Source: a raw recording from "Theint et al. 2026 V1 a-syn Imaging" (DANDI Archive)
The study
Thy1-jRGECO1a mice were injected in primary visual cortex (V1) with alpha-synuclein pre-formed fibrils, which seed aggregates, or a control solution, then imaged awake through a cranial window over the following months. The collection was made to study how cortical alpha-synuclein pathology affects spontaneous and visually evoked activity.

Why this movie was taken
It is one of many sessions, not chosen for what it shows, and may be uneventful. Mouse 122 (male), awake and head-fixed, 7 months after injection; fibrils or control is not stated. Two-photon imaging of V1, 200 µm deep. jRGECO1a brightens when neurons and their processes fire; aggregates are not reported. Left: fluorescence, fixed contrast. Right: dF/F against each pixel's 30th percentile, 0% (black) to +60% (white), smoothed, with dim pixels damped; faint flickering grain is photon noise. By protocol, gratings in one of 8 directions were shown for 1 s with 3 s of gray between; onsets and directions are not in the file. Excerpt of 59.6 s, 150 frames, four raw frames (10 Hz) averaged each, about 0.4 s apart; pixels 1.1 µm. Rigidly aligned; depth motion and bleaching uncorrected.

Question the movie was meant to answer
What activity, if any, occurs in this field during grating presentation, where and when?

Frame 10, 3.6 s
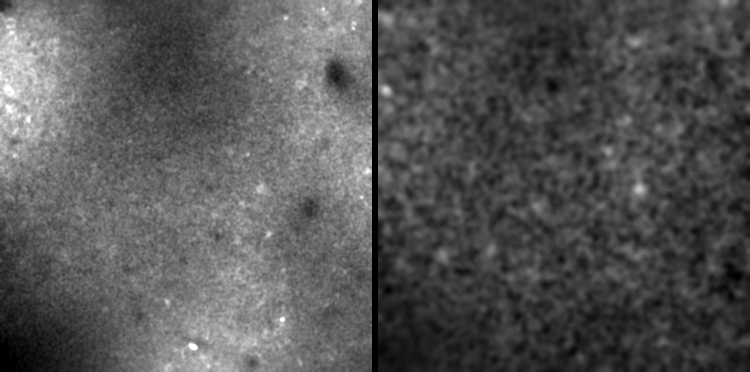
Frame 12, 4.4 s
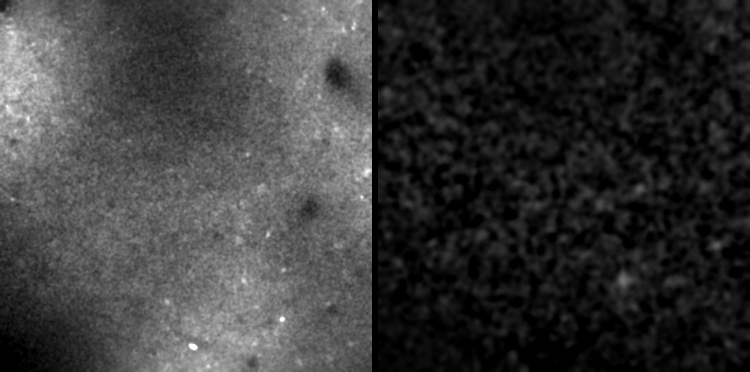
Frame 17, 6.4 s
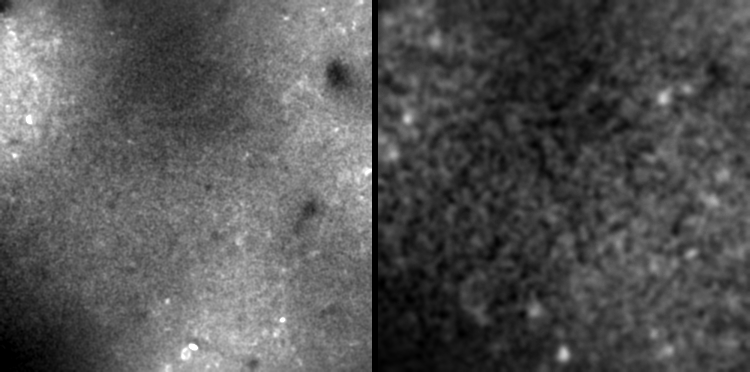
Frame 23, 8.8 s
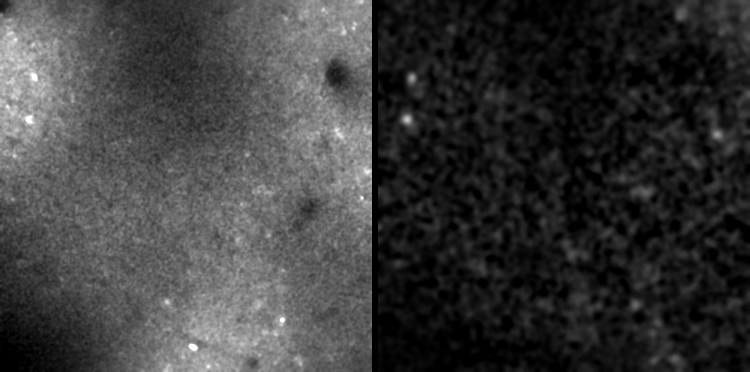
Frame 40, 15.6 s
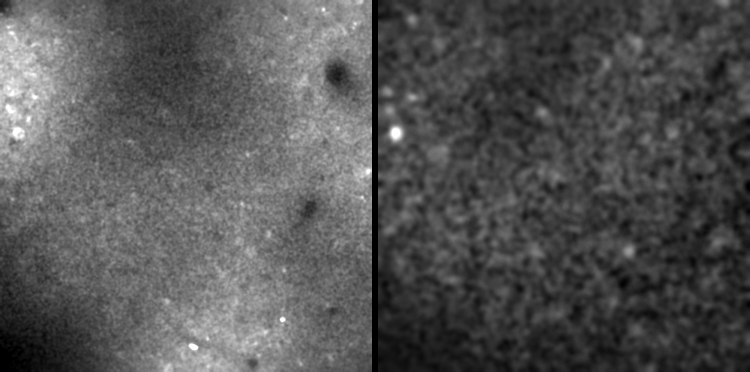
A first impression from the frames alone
The lower-right neuropil tends to rise before the shared peak, and the left side tends to keep its signal afterward. Seen: when the field is mostly dark, the residual signal changes sides with phase. It is lower right or right-central at 2.8, 10.0, 18.8, 34.0, 42.4, 47.2 and 54.4 s, ahead of the next rhythmic peak. It is left or left-central at 16.8, 20.4, 32.0 and 52.4 s, about 0.8-1.2 s after a peak. The notes report each asymmetry separately but never as one ordered pattern. Inference: activity may start in one part of the field and end in another, as a slow wave, a retinotopic difference or different input to the two sides. A tilt of the focal plane in each cycle, or drift of the baseline, could imitate this. Some cycles do not fit: the 17.6 and 42.0 s rises were strongest upper left, and several peaks were even.

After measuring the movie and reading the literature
Two cortex patches keep different stimulus-cycle time courses
While a mouse viewed gratings repeating every 4 seconds, one corner of the imaged patch of visual cortex was relatively brighter before each shared flash and the opposite corner after it, in most cycles; this looks like two different response shapes more than a wave, but the cause is untested.

Gratings recurred every 4 s by protocol, and the neuropil of this V1 field follows a 4 s clock. The first reader noticed that the faint signal between shared peaks changes sides. It does: in held-out cycles the lower-right minus upper-left difference reverses as predicted in 13 of 15, all 11 listed before and after frames have the stated sign, and odd and even cycles give similar maps (r=0.64). The reader's two exceptions are real.

The tests that would settle the cause cannot be run: grating onsets, retinotopy, depth position and varied intervals are missing. What can be said is about shape. In this movie upper left has a step twice as large (11.9 against 6.1 points) and a slower fall; lower right falls sooner, dips and climbs 5.5 points through gray in 13 of 15 cycles. Phase at 0.25 Hz spreads over 0.7 s, which looks like travel, but half-rise and half-fall differ by only about 0.15 s. Unlocked activity shows no lag gradient, by a measurement that recovers injected delays of 0.15 s and above. Two response shapes are therefore likelier than a wave. Still, a delayed copy fits the main movie as well as two time courses, and a purely evoked wave would escape the unlocked test.

Repeats are mixed. Some stimulus-locked difference between these quadrants holds in 5 of 5 other movies, but this polarity in only 2 of 5: the same mouse at 102 um (15 of 15 cycles) and another mouse (14 of 15). It fails in the same mouse at 70 um (10 of 15, p=0.06). The gray-period climb did not repeat at 102 um, so recovery from the previous grating is an inference for this movie only.

Artefacts: xy motion explains 13%. Static spots argue against dimming by blood as the main cause, and the change is not additive light. Depth motion or tilt remains the strongest rival: structure-based proxies remove more than half of the locked gradient in both same-mouse movies, though they may absorb real activity. Averaging and excerpting do not produce the lock; row scanning may produce part of the edge delay.

Nearest opened paper: ramp-up and ramp-down cells, attributed to recovery rather than prediction (PMC13496207). What is left as new is a contiguous layout in neuropil, which retinotopic centre-surround effects would make unsurprising (established knowledge). The source paper could not be read. Fibril or control status is unknown, so nothing here bears on alpha-synuclein.

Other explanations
1. Stimulus-locked depth motion or tilt (about 20%). Cannot be settled: no depth reference. For: absolute local-structure contrast plus xy shift cut the locked gradient from 5.81 to 2.33 (main) and 6.22 to 2.10 (rec_16235737); an earlier set with brightness-divided sharpness cut it from 2.84 to 0.91 (x) and 2.97 to 1.68 (y). Similar polarity in another mouse on the rig also fits. Against: these proxies include active structures and can absorb real activity; xy shifts alone explain 13% (30% in rec_16235737); few static spots, no clear cycle.
2. Blood-volume darkening (about 10%). For: sign and delay. Against: unsaturated static spots scale with neuropil at 0.16 (95% interval -0.11 to 0.47, four spots; second movie 0.03 to 0.34, five spots) where an injected gain gives 1.18 and 1.16; vessel areas show no clear cycle. A partial share remains possible: the second interval excludes zero.
3. Wave or delayed spread, the first reader's first suggestion (about 7%). For: smooth 0.25 Hz phase gradient, model tie, edge delay. Against: no delay in unlocked activity with a test that detects one, though a purely evoked wave would escape that test.
4. Anticipation (about 5%). For: climb before the peak. Against: fixed timing cannot separate it from recovery; PMC13496207 attributes such ramps to recovery.
5. Monitor light or baseline artefact (about 4%). Against: modulation scales nearly with brightness (slope 0.95, intercept 12.9 raw units).
6. Different direction tuning of the zones (about 4%): direction order unknown.

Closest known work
Nearest: PMC13496207 (opened by keyword passages). Awake mice passively viewing repeated audiovisual stimuli have stimulus-activated 'ramp-down' and stimulus-inhibited 'ramp-up' cells; ramps reflect recovery from the stimulus, not prediction. Same: two time courses, a climb in gray. Differs: single cells, medial visual and parietal cortex (V1 said to be similar, unpublished), 0.2 s stimuli. Left as new: only the contiguous neuropil zones within one field; the passages read describe no such map.
PMC5519560 (opened by passages): V1 neuropil responds reliably to gratings and is highly coherent, with correlation falling slowly with distance. Differs: no phase or ramp map in the passages read.
PMC11002944 (opened by passages): activation then depression after microstimulation and visual stimulation, with haemodynamics. Differs: 10 s stimuli, GCaMP6s.
PMC9376099 (not opened, abstract): visually evoked 30-50 Hz and 3-6 Hz traveling waves, far faster.
PMC10849505 (not opened, abstract): learned stimulus timing in V1 layer 2/3.

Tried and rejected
Not favoured: wave, though not fully excluded. In-plane motion: 13%. Multiplicative dimming as main cause: rejected by static spots with an injected control. Additive light: not favoured. The first static-spot test included saturated spots (35% and 83% of pixels at ceiling) and was redone. Recovery in gray as a general account: it failed in rec_16235737. Field matching between movies failed (best xcorr 0.12-0.19). A check ended in an error after its brightness test; motion was redone in a check. Could the processing make it? There is no projection. Four raw frames are averaged and a cycle is 40 raw frames, ten whole bins, so averaging does not alias the rhythm, but it limits timing to 0.4 s. Row scanning can add up to 0.1 s top-to-bottom, not the 0.7 s phase spread or the different shapes. Per-tile baselines shift levels, not cycle phase. Only 600 of 1500 raw frames, 15 cycles, were available, so the whole session is untested. Not done: 10 Hz analysis.

